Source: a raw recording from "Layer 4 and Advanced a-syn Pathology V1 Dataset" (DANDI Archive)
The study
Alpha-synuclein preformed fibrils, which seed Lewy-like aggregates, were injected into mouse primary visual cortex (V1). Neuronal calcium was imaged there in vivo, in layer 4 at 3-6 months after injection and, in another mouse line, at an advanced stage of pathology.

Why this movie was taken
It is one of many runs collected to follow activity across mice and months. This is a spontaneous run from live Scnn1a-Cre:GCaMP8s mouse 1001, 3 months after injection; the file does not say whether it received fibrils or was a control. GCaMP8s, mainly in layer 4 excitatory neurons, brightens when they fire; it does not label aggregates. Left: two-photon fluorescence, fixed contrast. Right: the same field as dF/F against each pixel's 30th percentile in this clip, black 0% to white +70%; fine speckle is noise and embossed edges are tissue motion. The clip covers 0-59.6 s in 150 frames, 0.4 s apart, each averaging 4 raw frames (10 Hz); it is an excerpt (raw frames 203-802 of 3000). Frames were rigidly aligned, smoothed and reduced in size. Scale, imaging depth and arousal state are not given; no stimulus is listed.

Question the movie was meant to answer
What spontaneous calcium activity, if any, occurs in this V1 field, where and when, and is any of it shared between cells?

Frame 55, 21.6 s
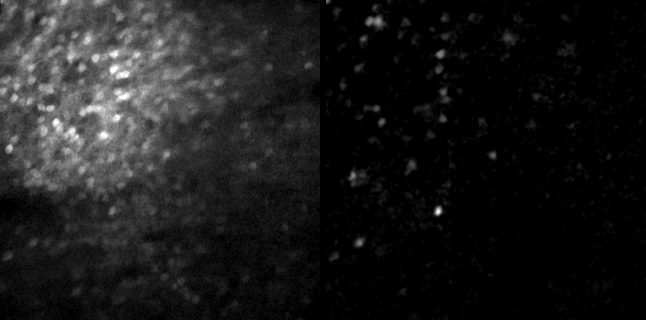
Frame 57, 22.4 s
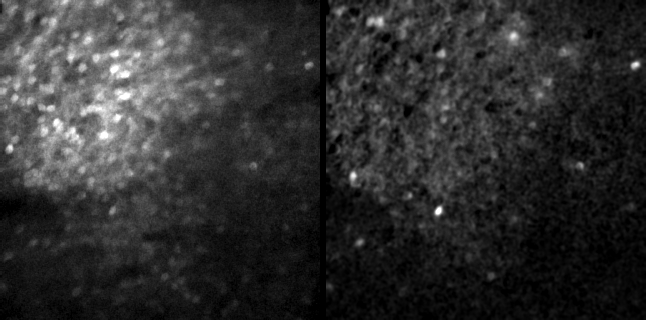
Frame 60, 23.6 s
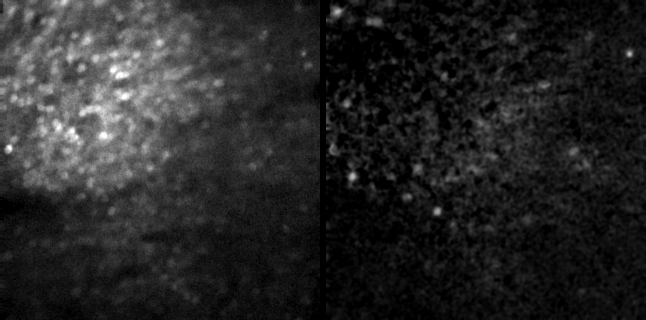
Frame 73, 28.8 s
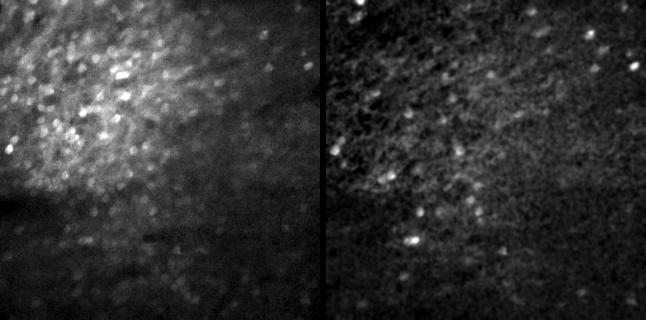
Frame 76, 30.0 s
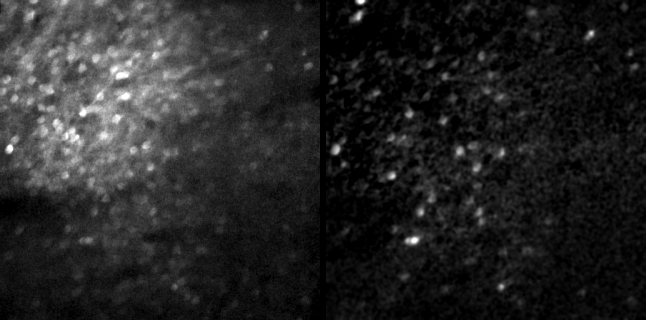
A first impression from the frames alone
A local ensemble returns about 30 s after its first appearance. Seen: the upper three string somata active at 20.4-21.6 s (frames 52-55) reappear by eye at the same places at 52.0-54.4 s (frames 131-137). The fourth position is up at 20.4 s and again, roughly, near 49-50 s. The pair near the top and the lower-margin neuron are raised in both windows (about 17-23 s and 49-54 s). The notes called this string a single episode. Known: local cortical ensembles can recur spontaneously. Inference: recurrent wiring or common thalamic drive could re-engage these cells. The main rival is that the tissue returned to the same depth, because jumps at 22-24 and 46-50 s lie next to both windows.

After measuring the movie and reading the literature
Some neurons brighten together twice; cause undecided
Six of nine checked cell positions (three in a row, a nearby pair and one edge cell) brighten in two periods about 30 seconds apart in one minute of recording, but the number of returning cells across the field does not clearly exceed chance, and a shift in imaging depth, a field-wide state and a local circuit cannot be told apart.

The test that would settle this, a z-stack or calcium-independent label, does not exist here, and the count of returning cells does not clearly beat chance. What follows is therefore a sound observation with an undecided cause.

Seen: six of nine measured positions brighten in both periods. Three string cells rise by 17-34 points of dF/F above their surround at 20.4-21.6 s and 19-26 at 52.0-54.4 s, and sit near zero between. The pair near the top and the edge cell at (26,175) also return. The fourth string cell, a neighbour touching the third, and the cell at (111,210) do not. The fourth cell's 49-50 s signal is the end of a separate episode from about 30 s. Centroids match closely for two string cells; the third is blended with its neighbour in the first window. So part of the string returns, not the string.

Against a special recurrence: 23 of 148 active cells were up in the first window and 8 of those in the second, where shifted traces give 5.1±1.9 (p 0.10). A hypergeometric test gives 0.039, but for hand-picked windows. No window pair exceeded the shift null in this movie or in any of five others. These nulls are weak for a 60 s excerpt with slow bouts.

Depth or a field-wide state: texture between cells, with 25 px around every position excluded, resembles itself across the two windows more than 97.6% of window pairs do, and a template from the first window tracks the string's return (r 0.79, largest rolled value 0.68). Five of the six recurring cells fall within 22.8-23.2 and 53.6-54.8 s, close to two of six peaks in texture change. But a template from 0-3.6 s, when the string is off, does as well (0.81), only 8 of 23 first-window cells follow the match, 7 run opposite, and the result fails outside the bright territory. So texture match alone does not make the string visible. I had given the field-wide reading 60%; this control lowers it to about 45%. Texture here is itself GCaMP, so depth and shared activity cannot be separated (inference). Somata are also said to change little with shifts of a few microns, while GFP-only neurons show smaller shared changes.

Untested: wiring, thalamic drive, arousal and fibril effect; fibril status is unknown. Frame averaging and smoothing could blur timing and merge touching cells but not create these localised rises (inference, supported by left-panel traces for five of six).

The nearest paper opened, PMC8376248, already shows recurring spontaneous ensembles in visual cortex with shuffle controls. At most a layer 4 example would be new, and it is not established. No source paper was found.

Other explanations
1. Slow activity overlapping by chance, picked by eye: about 25%. For: 8 of 23 first-window cells are active again in the second, 5.1±1.9 by circular shift, p 0.10; no window pair beats the shift null, p 0.98; three of five string positions at 22% each gives 0.07. Against: hypergeometric p 0.039 for these hand-picked windows; similar offsets twice. Shift nulls are weak for 60 s of slow bouts.
2. Local ensemble recurring through wiring or common thalamic drive: about 25%. For: same somata, similar offsets twice, selective membership; 0-3.6 s texture matches without the string, which favours real activity. Against: count not above shift null; cell-pattern similarity barely changes without the named cells (0.315 over 148, 0.289 over 139); cause untested, no stimulus, behaviour or connectivity data.
3. Residual lateral motion: about 3%. The windows differ in residual shift (0.08,-0.01 against -0.14,-0.10 px), and gradients were regressed out.
4. Noise, display or splice artefact: about 2%. Rises are 6-15 times the spread of quiet blocks.
Fibril effect: not assessable; injection status unknown.

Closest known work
PMC8376248 (opened, passages read), the nearest: spontaneous ensembles in mouse visual cortex recur within and across days beyond shuffles (2.8 against 0.8 stable ensembles). Same: visual cortex, two-photon, spontaneous co-active sets returning. Differs: layer 2/3, GCaMP6, weeks, shuffle-tested. Left as new: at most a layer 4 example, which this movie does not establish.
PMC8643497 (opened, passages): striatal fibril seeding raises layer 2/3 somatosensory activity; correlation rises during whisking, not stationary epochs. Different area, layer and injection; no recurrence claim in the passages read.
PMC7318612 (opened, passages): axial shifts of several microns alter ROI brightness, but somata change relatively little, which weakens the depth rival.
PMC12119086 (opened, passages): GFP-only V1 neurons show activity-like, vessel-linked changes, smaller than calcium signals; allows a non-spiking contribution.
Miller et al. 2014 is cited in PMC8376248; not opened.

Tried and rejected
- Checks failed on library errors.
- First structural measure rejected: its background filter mixes in nearby active somata. With masking similarity fell from about 0.2 to 0.08-0.13, keeping a high rank overall.
- Cross-half prediction of single cells from masked texture: S2 p 0.017, S4 and P1 p 0.000 of 60 rolls; not significant for S1 0.20, S3 0.13, S3b 0.07, P2 0.57, LM 0.90, LL 0.67. Not relied on.
- Initial population-similarity test (p<0.001, r 0.315): windows chosen after seeing the data, and field-wide change also produces it; not evidence for a local ensemble.
- Texture template as proof of a depth return: rejected after the template control.
- Not possible here: all 3000 raw frames, z-stack, calcium-independent label.

